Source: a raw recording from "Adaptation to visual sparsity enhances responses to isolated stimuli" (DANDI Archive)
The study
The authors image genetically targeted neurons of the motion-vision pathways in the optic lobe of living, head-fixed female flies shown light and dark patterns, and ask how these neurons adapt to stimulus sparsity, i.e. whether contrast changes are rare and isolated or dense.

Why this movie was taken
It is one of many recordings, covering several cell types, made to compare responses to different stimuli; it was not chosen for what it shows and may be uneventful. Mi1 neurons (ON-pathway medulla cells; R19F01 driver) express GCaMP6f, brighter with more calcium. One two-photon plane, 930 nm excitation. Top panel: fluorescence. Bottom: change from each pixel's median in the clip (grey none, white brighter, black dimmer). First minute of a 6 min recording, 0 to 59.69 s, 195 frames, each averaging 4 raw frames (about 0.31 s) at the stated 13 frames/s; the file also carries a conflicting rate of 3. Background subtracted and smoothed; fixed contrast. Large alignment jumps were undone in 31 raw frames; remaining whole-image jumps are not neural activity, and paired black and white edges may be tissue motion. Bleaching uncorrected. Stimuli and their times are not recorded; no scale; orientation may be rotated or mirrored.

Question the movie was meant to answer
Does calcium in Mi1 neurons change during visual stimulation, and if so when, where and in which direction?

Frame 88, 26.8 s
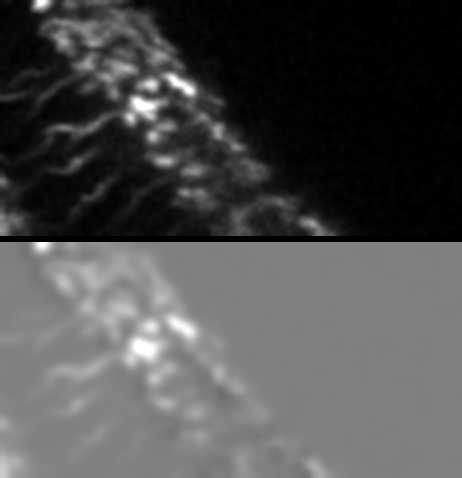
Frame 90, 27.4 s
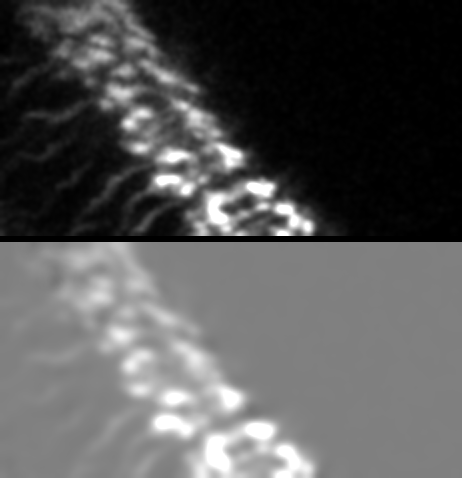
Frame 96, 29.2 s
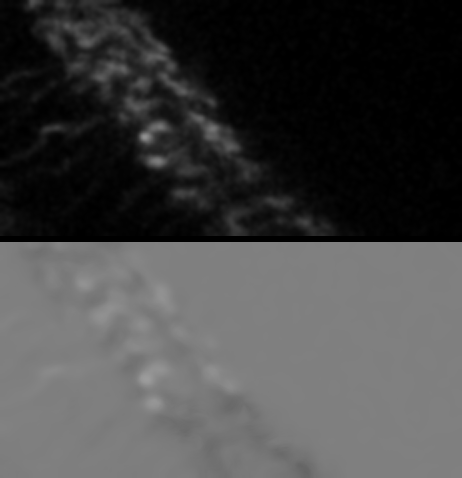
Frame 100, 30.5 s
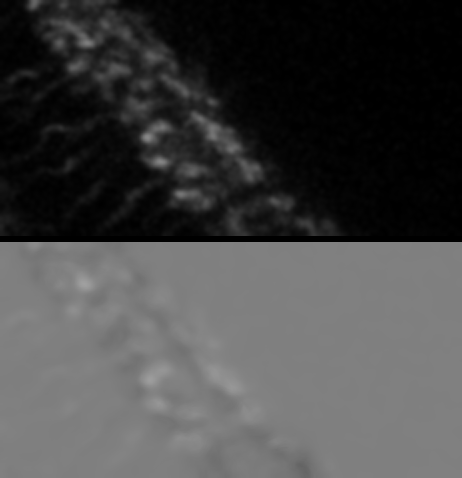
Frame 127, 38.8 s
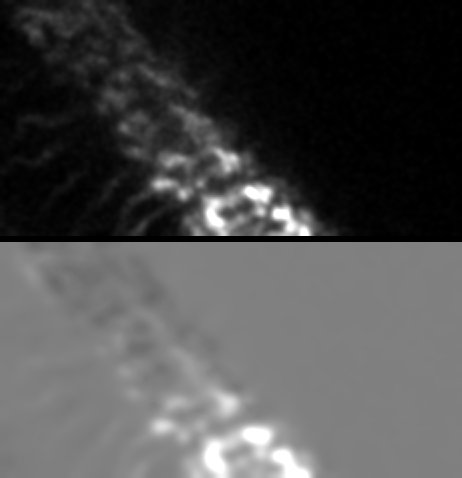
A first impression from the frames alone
Tissue switches between two resting positions, beginning at the first calcium wave and changing again around each later wave. In every sharp frame shown up to 27.1 s the array sits in about the same place. At 27.4 s, during the first wave, it jumps to a second position. It then alternates between what look like the same two places: original at 28.9 to 30.5 s, displaced at 32.3 to 35.7 s, original at 37.2 s, displaced at 38.8 to 39.1 s, original at 40.9 s, displaced at 42.2 to 42.5 s, original at 44.3 s, displaced at 45.8 to 46.2 s, original at 46.8 s, displaced from 48.6 s, back by 55.4 s and displaced again by 56.0 s. Each wave has a switch into the displaced position at its start or midway. Ordinary drift should not give two recurring positions. The fly may contract a muscle or change posture when an edge appears, making this an unrecorded behavioural response. Alternatively, registration may lock onto a different match when local brightness changes. Either way, the displacement is correlated with the calcium signal and biases the change panel.

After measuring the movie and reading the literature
Image hops between two positions: probably alignment errors
In one minute of one fly brain recording the whole picture snaps back and forth between two positions, more likely because of leftover errors in the image-alignment software than because the fly moved, although the raw images that would settle this are not available.

What could not be tested comes first: the raw unaligned frames, the authors' shift table and a view of the fly are not available, so the cause of the hops is inferred. My attempt to recreate them by simple whole-frame registration also failed.

Mi1 neurons form a diagonal strip of arbors that brighten with calcium. The first reader saw the tissue switch between two places from the first late wave onward and suggested a twitch of the fly or an alignment error.

The two places are real in the pixels: 108 well-matched frames at one and 69 at the other, about 20 display pixels apart sideways and 12 vertically, with 1-2 pixels of scatter. The timing claim is wrong in part. The second position already occurs at 2.2-2.5 s and 25.8 s, a third occurs at 52.9-54.5 s, and only 4 of 19 late switch frames fall in waves, against 3.8 expected by chance.

After 26 s the position follows where along the strip the light is: the picture sits up and left when the lower-right end is relatively bright (AUC 0.87; 0.90-0.96 in three blocks). Before that the rule fails: 2 of 20 frames with a similar balance were displaced, against 36 of 42 later. The association is therefore not a sufficient cause, and shows no order in time.

The hop is nearly rigid and finished within about one raw frame: most blended frames at switches hold about a quarter, half or three quarters of the second image. Either an alignment error or a fast movement would look like this.

I favour processing, at about 0.65. The record says the deposited alignment contained large jumps, undone in only 31 raw frames here, and that others may remain. One of five other movies shows a single frame displaced by nearly the same amount in the opposite direction; none of five shows sustained switching. Uncorrected brain movement keeps about 0.28. Brightness balance changed in the B direction at 8 of 10 switches, which either explanation allows, and a background-pattern test was inconclusive.

Preparation of the clip could itself have contributed: the authors' alignment, its partial undoing, and border cropping all act on image position. Averaging four raw frames explains the blended frames but cannot create runs of up to 17 displaced frames.

Sudden jumps of motion correction among local maxima are known (PMC6305597). The source paper was not found. The practical point is modest: in this clip, fixed-pixel traces and the change panel mix calcium with displacement, so frames should be re-aligned before wave shape or timing is measured.

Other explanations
1. Real brain movement that alignment failed to remove, behavioural or not: 0.28. For: no simulation reproduced an alignment error; the lower-right/upper-left balance stepped in the B direction at 8 of 10 switches, which a move within the illumination field or focus could cause (activity driving the alignment could too); size plausible (inference). Against: a rigid in-plane shift is what alignment should remove; little new deformation at a switch, while slow deformation over the minute is present; no excess of switches in waves. Test needed: raw frames and a behaviour camera; neither available.
2. Alignment locking to the neighbouring medulla column, as the specific mechanism within the processing explanation: below 0.1. Against: no autocorrelation peak there; the vector is about 17 degrees off the strip axis (cosine 0.96).
3. Scanner or stage glitch: 0.05; untested.
4. Drift or noise alone: below 0.02; the gap is about ten times the within-state scatter.
A fixed background-pattern test to separate alignment from movement was inconclusive: A versus B peaked near the offset (0.154 at -11,-22), but within-state controls peaked as high (0.13-0.17) at unrelated offsets.

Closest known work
Nearest: PMC6305597 (opened), two-photon lateral motion correction. It reports registration that jumped among local maxima, seen as sudden jumps, and instability with weak, sparse dendrite data. Same: sudden alignment jumps unrelated to true position. Differs: not Drosophila in the passages read, and those passages do not link the jumps to where calcium is high. Left as new: at most an association between picture position and brightness balance in one clip, cause untested.
PMC10103069 (opened): Drosophila retinal muscles move the retina and shift receptive fields; a lead for a behavioural reading, but the passages read do not show medulla translation.
PMC12214772 (opened): brain motion confounds calcium imaging in moving larvae; general relation only.
PMC4754735 (moco), PMC9142688 (PatchWarp): search abstracts only, not opened.

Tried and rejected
Switches clustered in waves: not supported, 4 of 19 against 3.8 expected, p = 0.49. Total brightness as trigger: weak. Brightness balance as a sufficient trigger: fails before frame 85, 2 of 20. Lead or lag of brightness: peak at zero lag, no order. Column aliasing: no autocorrelation peak. Recreating the error by simple registration: failed. Blank or low-noise borders: none in B, but the clip was cropped, so uninformative. Fixed background pattern: inconclusive. Earlier blend fits chose poorly matched frames, which favours half blends, and failed on 181 and 182; replaced by a check on all boundary frames. The AUC of 1.0 in wave frames rests on 27 autocorrelated frames in four waves, one of which has no A frames, so it is not used as main evidence. First registration script failed with a code error.

